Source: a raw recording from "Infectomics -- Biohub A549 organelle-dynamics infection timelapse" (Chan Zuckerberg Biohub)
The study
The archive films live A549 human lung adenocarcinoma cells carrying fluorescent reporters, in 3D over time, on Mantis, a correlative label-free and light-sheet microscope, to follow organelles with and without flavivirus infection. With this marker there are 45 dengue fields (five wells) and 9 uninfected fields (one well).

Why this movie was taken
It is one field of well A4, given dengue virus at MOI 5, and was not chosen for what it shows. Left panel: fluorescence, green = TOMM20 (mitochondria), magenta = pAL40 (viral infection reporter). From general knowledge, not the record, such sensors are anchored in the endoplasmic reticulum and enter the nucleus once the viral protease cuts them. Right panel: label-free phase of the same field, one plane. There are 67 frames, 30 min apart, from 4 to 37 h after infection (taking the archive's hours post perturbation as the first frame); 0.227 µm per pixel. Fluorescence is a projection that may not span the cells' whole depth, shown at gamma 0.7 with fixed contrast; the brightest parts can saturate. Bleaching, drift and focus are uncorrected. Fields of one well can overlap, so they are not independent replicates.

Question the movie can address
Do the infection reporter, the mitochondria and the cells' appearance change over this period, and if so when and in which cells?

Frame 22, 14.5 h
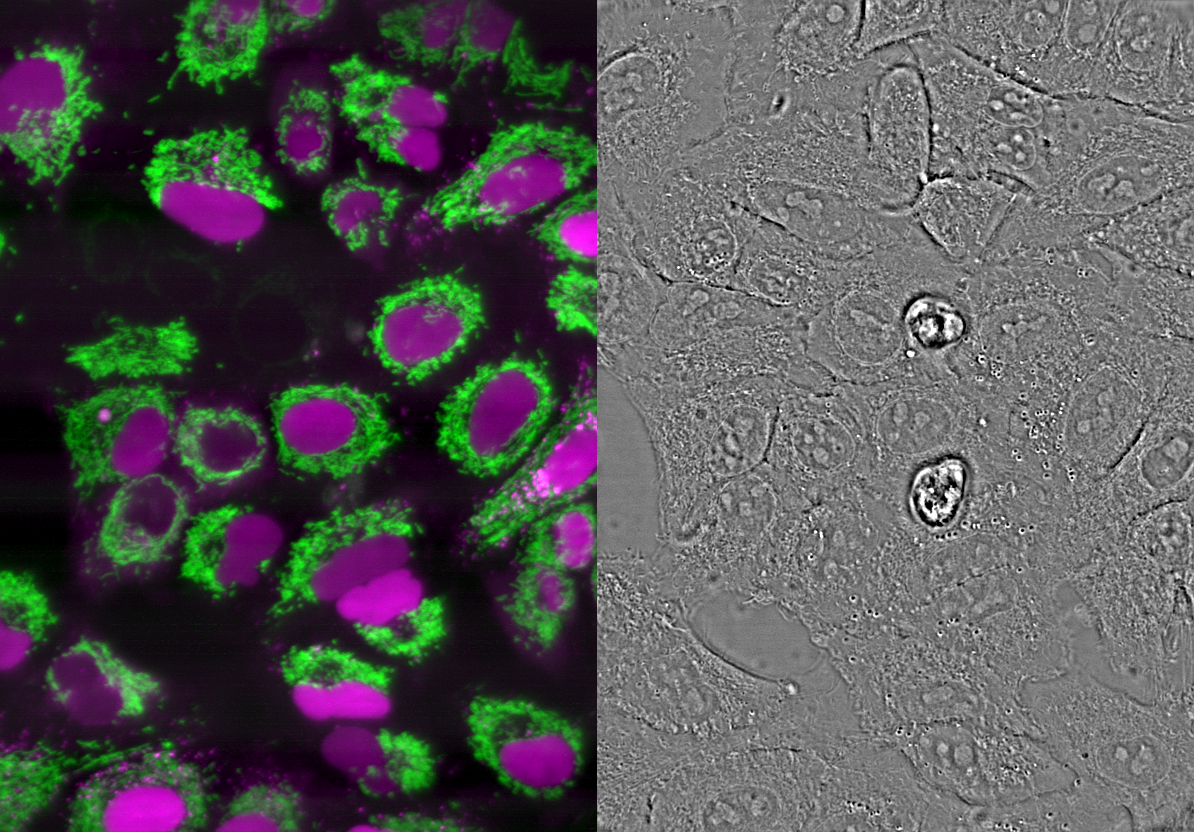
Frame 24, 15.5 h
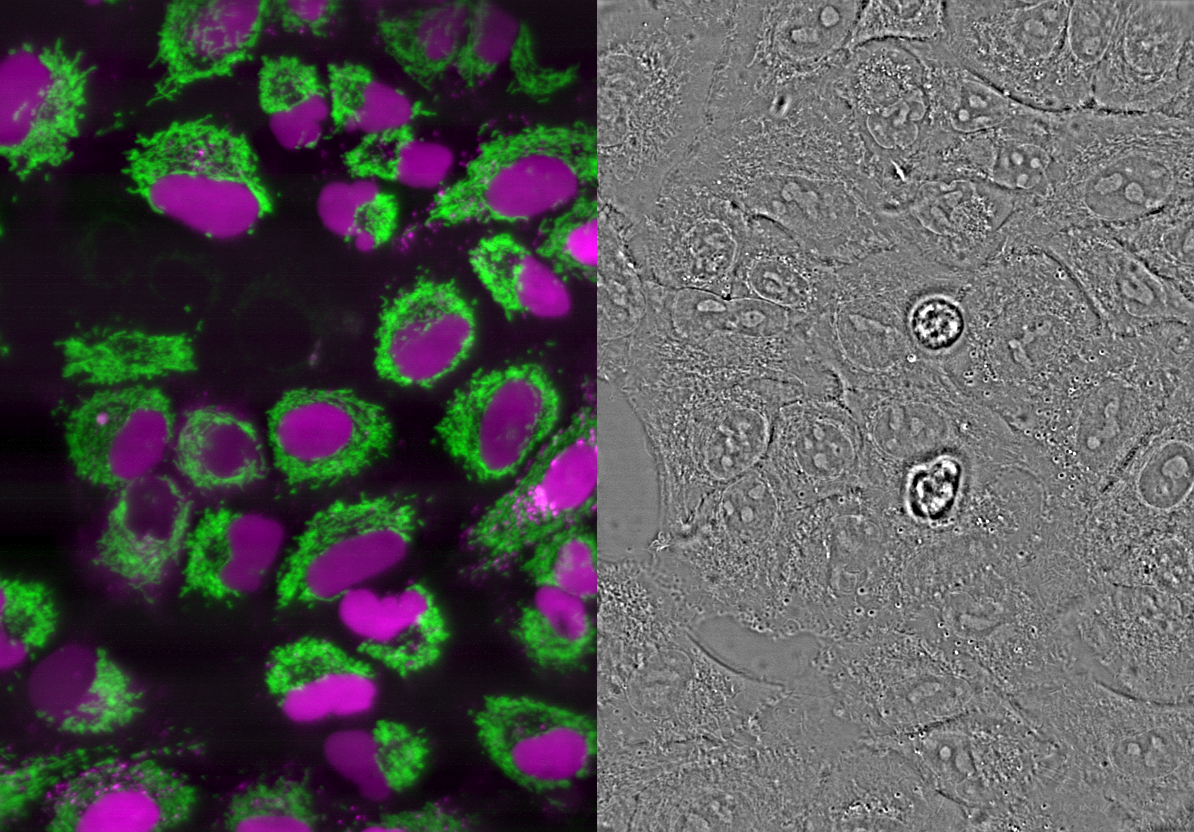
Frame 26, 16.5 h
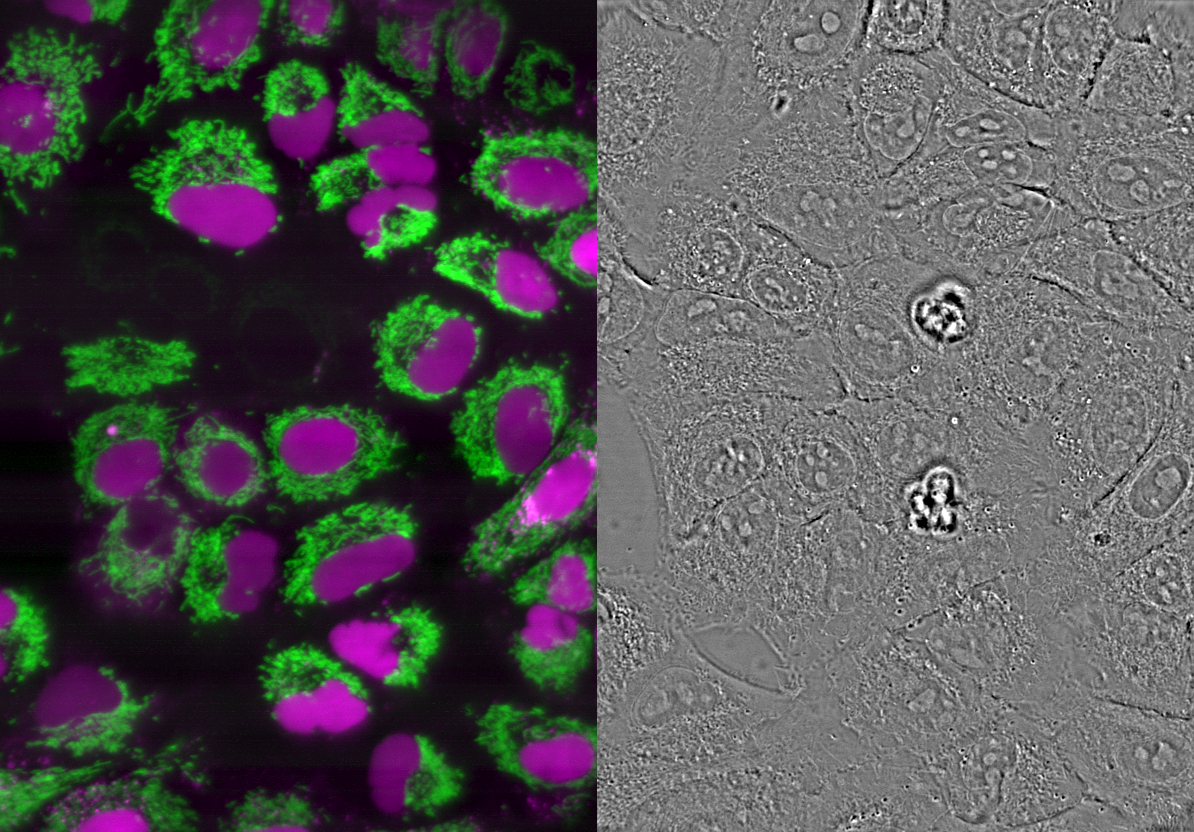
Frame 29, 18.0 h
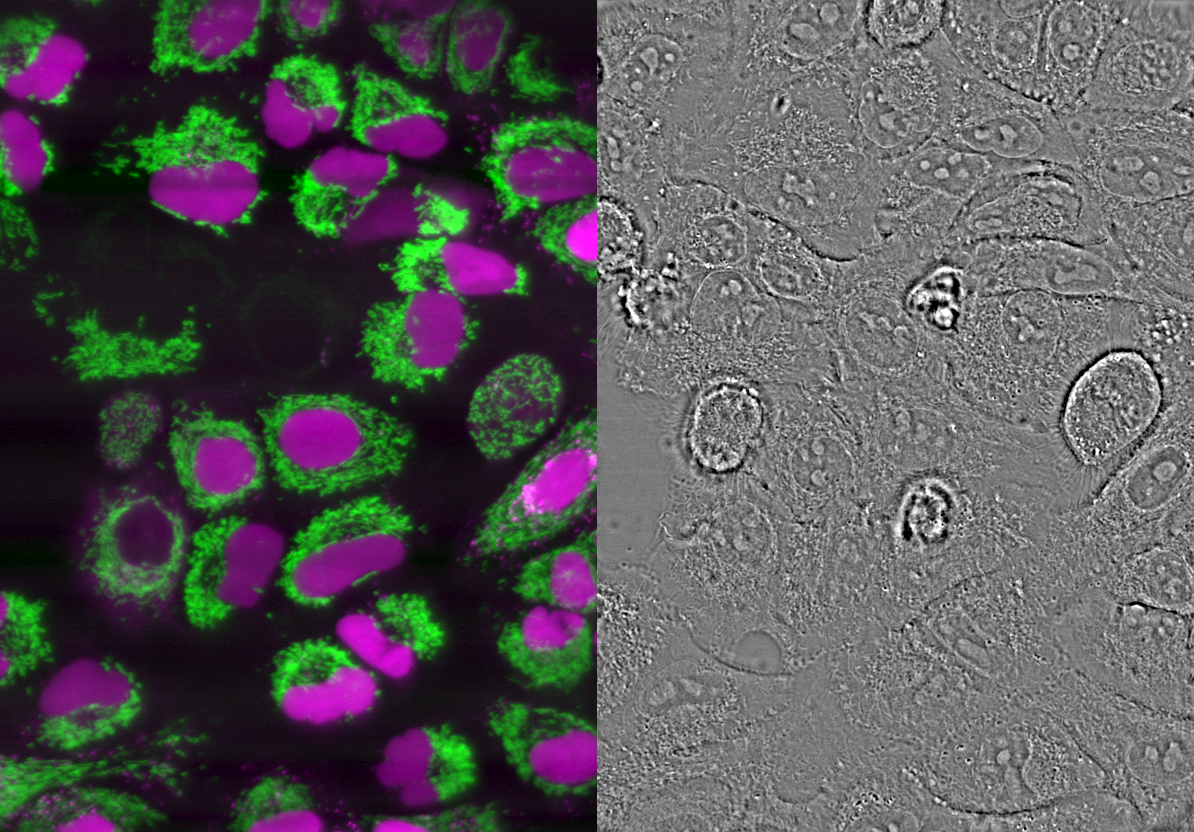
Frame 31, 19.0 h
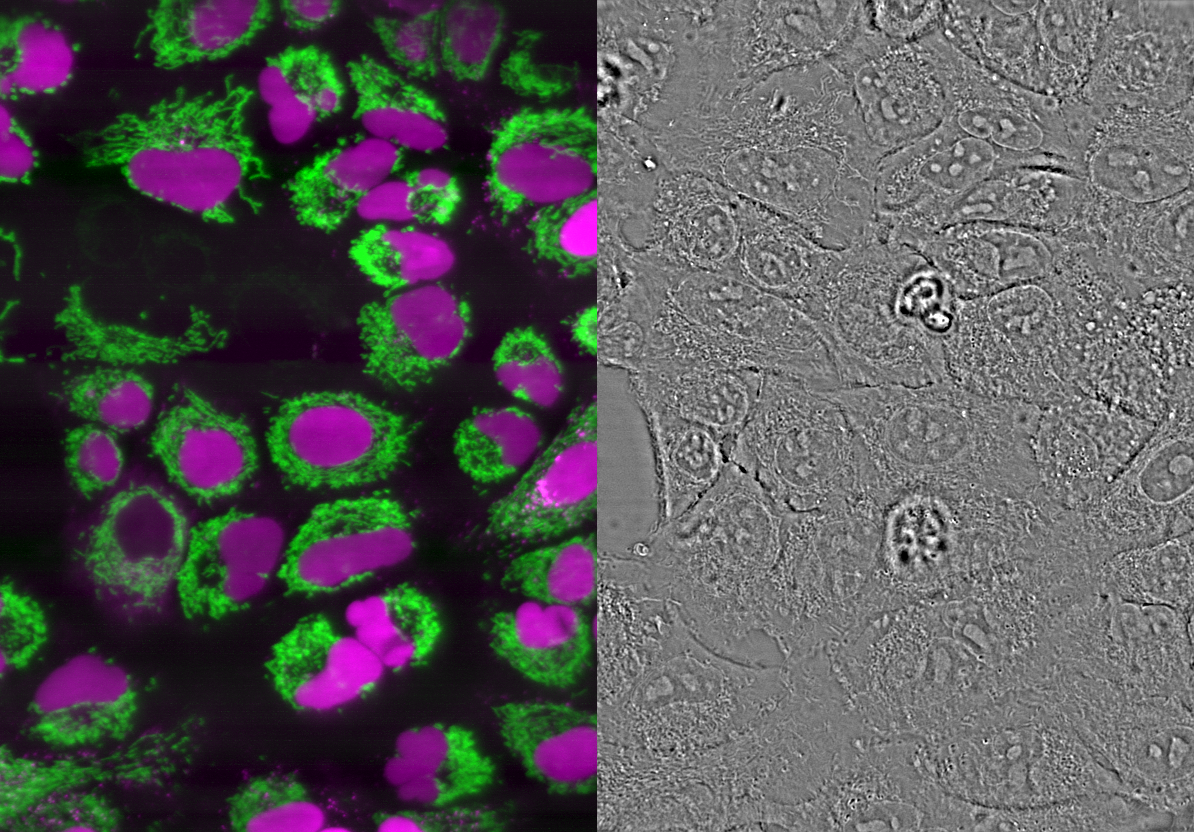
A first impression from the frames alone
Nuclei rebuilt after mitosis in reporter-positive cells become lobed or bent, while some undivided filled nuclei stay smooth. Frames: the large central nucleus fills and stays a smooth oval for about 10 h. Within 1 to 2 h of its division near 24.5 h, both daughter nuclei are notched or bent around a mitochondrial mass. The 14.5 h lower daughter becomes lobed by 15.5 h and forms a flower of lobes around a mitochondrial hub by 21.5 to 25.5 h. Both nuclei of the 18.5 h pair become bent or two-lobed by 20.5 to 21.5 h. Daughters of the 6.0 h division, made before any filling, rebuilt round nuclei. The notes treat lobing as local indentation and do not connect it to mitosis. Inference: envelope reassembly in a cell with virus-remodelled ER, or with damaged nucleoporins or lamina, may give a soft nucleus that the centrosomal region can indent. The bridge cell became lobed by 9.5 h without a seen division, and the upper-left nucleus bends late without one, so mitosis is not the only route. Some daughters smooth out again by 28.5 h, so part of this may be ordinary early-G1 shape.

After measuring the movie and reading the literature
Some nuclei lobe after division; viral cause unproven
In three dengue-treated movies, 5 of 14 readable families of dividing, reporter-positive cells rebuilt clearly notched or lobed nuclei and the others stayed mostly smooth, while by eye 4 of 8 readable uninfected families also had a bent or notched daughter nucleus, so nothing here ties the shape to the virus.

What could not be tested comes first: nuclear shape after mitosis in uninfected cells on the same scale, because the reporter does not fill their nuclei and the segmentation fails on them. Cause and mechanism are therefore untested.

What is seen. In the main field 3 of 5 measured families that divided after the reporter filled the nucleus rebuilt clearly notched or lobed nuclei. The ~18.5 h pair came from a smooth mother (solidity .98), fell to .82 and .80, and one stayed at .76-.82 for about 10 h at the frames sampled. The 14.5 h pair is lobed, one as a flower around mitochondria. The 24.5 h pair is a weak case. Nuclei not seen to divide also bend: 3 of 7 tracks in this field, one of them partly inflated by a merge.

In other dengue wells it is the exception. B4 has 2 clearly lobed families of 5, A3 none of 4, and B2 none clear among few usable tracks, one of which read .89 briefly. Over main, B4 and A3 that is 5 of 14 families. One B4 mother was already cleft before filling.

Uninfected daughters do it too: by eye, 4 of 8 readable families in two fields of one well had a bent or notched nucleus 1.5-5 h after division. These are voids among mitochondria in a projection, so some may be overlapping or separate nuclei, and the rate cannot be set against the dengue figure.

What goes against an ordinary explanation. Daughters were more often irregular than the comparison nuclei in all three dengue movies, 8 of 26 against 4 of 29 in total (p = .057; singly .24, .32, .64). Removing a duplicate widens the gap, and the comparison group contains some earlier daughters and tracks that cross a division. Sisters resemble each other (p = .023, 12 pairs), but the mother's shape is a poor predictor. Two lobed nuclei briefly lost their reporter to the cell, which might mean fragile envelopes.

My reading, partly inferred, is ordinary A549 irregularity appearing after mitosis (about 65%), with a viral contribution possible (about 20%). The nearest paper opened describes lobulated nuclei with vimentin in the concavity, including TGFbeta-treated A549; others link lobulation or blebs to mitotic exit, and flaviviruses to nuclear-pore damage and kidney-shaped nuclei. Only the live timing in dengue-treated cells is left as new. The record has no paper. A nuclear marker in every well would settle it.

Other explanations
Infection adds to lobing after mitosis in some cells, about 20%. For: daughters lower in all three movies, M3 lobed about 10 h from a smooth mother, transient reporter leakage, published nuclear-pore and kidney-shape effects of flaviviruses. Against: 9 of 14 filled families not clearly lobed; uninfected lobing in 4 of 8 families by eye; clefts before filling in B4. Dose per cell unknown.
Mitotic error (abnormal segregation) makes the flower nuclei, about 10%. For: multi-lobed M2b and B3. Against: most divisions look bipolar. Chromosomes are not labelled.
Projection overlap or segmentation as the whole cause, about 5%. It distorts single values (U2, and B4a/B4b merged into one contour), and an uninfected 'dumbbell' or two-void nucleus could be two overlapping or separate nuclei. It does not explain M3b or the flower seen over many frames.
Early-G1 shape can explain M7 and part of M5, not M3b or M2a.

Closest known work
Nearest opened: PMC11647624 (passages). Lobulated or crumpled nuclei with vimentin in the concavity; TGFbeta raises nuclear dysmorphia in A549 and vimentin loss largely prevents it. Same: cell line and indented shape. Differs: fixed, no virus, no division history.
PMC4350100 (passages): nuclear lobulation in HeLa after YB-1 knockdown, ascribed to faulty envelope reassembly with mislocalised microtubules. Same: lobes arising at mitotic exit. Differs: knockdown, no virus.
PMC13761373 (passages): live imaging, nuclear blebs typically form within 12 h after mitosis and precede ruptures. Same: timing from mitosis, and perhaps the leakage. Differs: blebs, MEFs, no virus.
PMC7354628 (passages): DENV and ZIKV alter nucleoporins in Huh-7; cites kidney-shaped nuclei in ZIKV-infected cells with NS3 in the concave face. Differs: no division history.
PMC10754076 (passages): perinuclear flavivirus replication compartments; no nuclear-shape passage among the terms searched.
PMC13288479 (abstract only): asymmetric WNV and ZIKV vesicle clusters beside the nucleus, A549 included.
Left as new: only the live timing of lobing from division in dengue-treated A549 families.

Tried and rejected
Same segmentation on unfilled nuclei: outlines whole cells, so control nuclei were scored by eye, unblinded. Backward tracking of mothers past filling gives false low values (momB1, early momM3). momB3 read .94-.98 over 6 frames although the nucleus is visibly lobed, so that track was not used. Not measured: M1, B3b, some B2 daughters (untracked); M6 (sisters merged); M8 (too few frames). C1 was left out because it divided at f8-10, before clear filling, although C1b read .84 at f12; C6 was tracked but not scored. B2 V6's late fall to about .80 is probably a merge (inference). Phase was not used for shape. Control families D and F unreadable. Only 2 of 4 listed control fields opened.

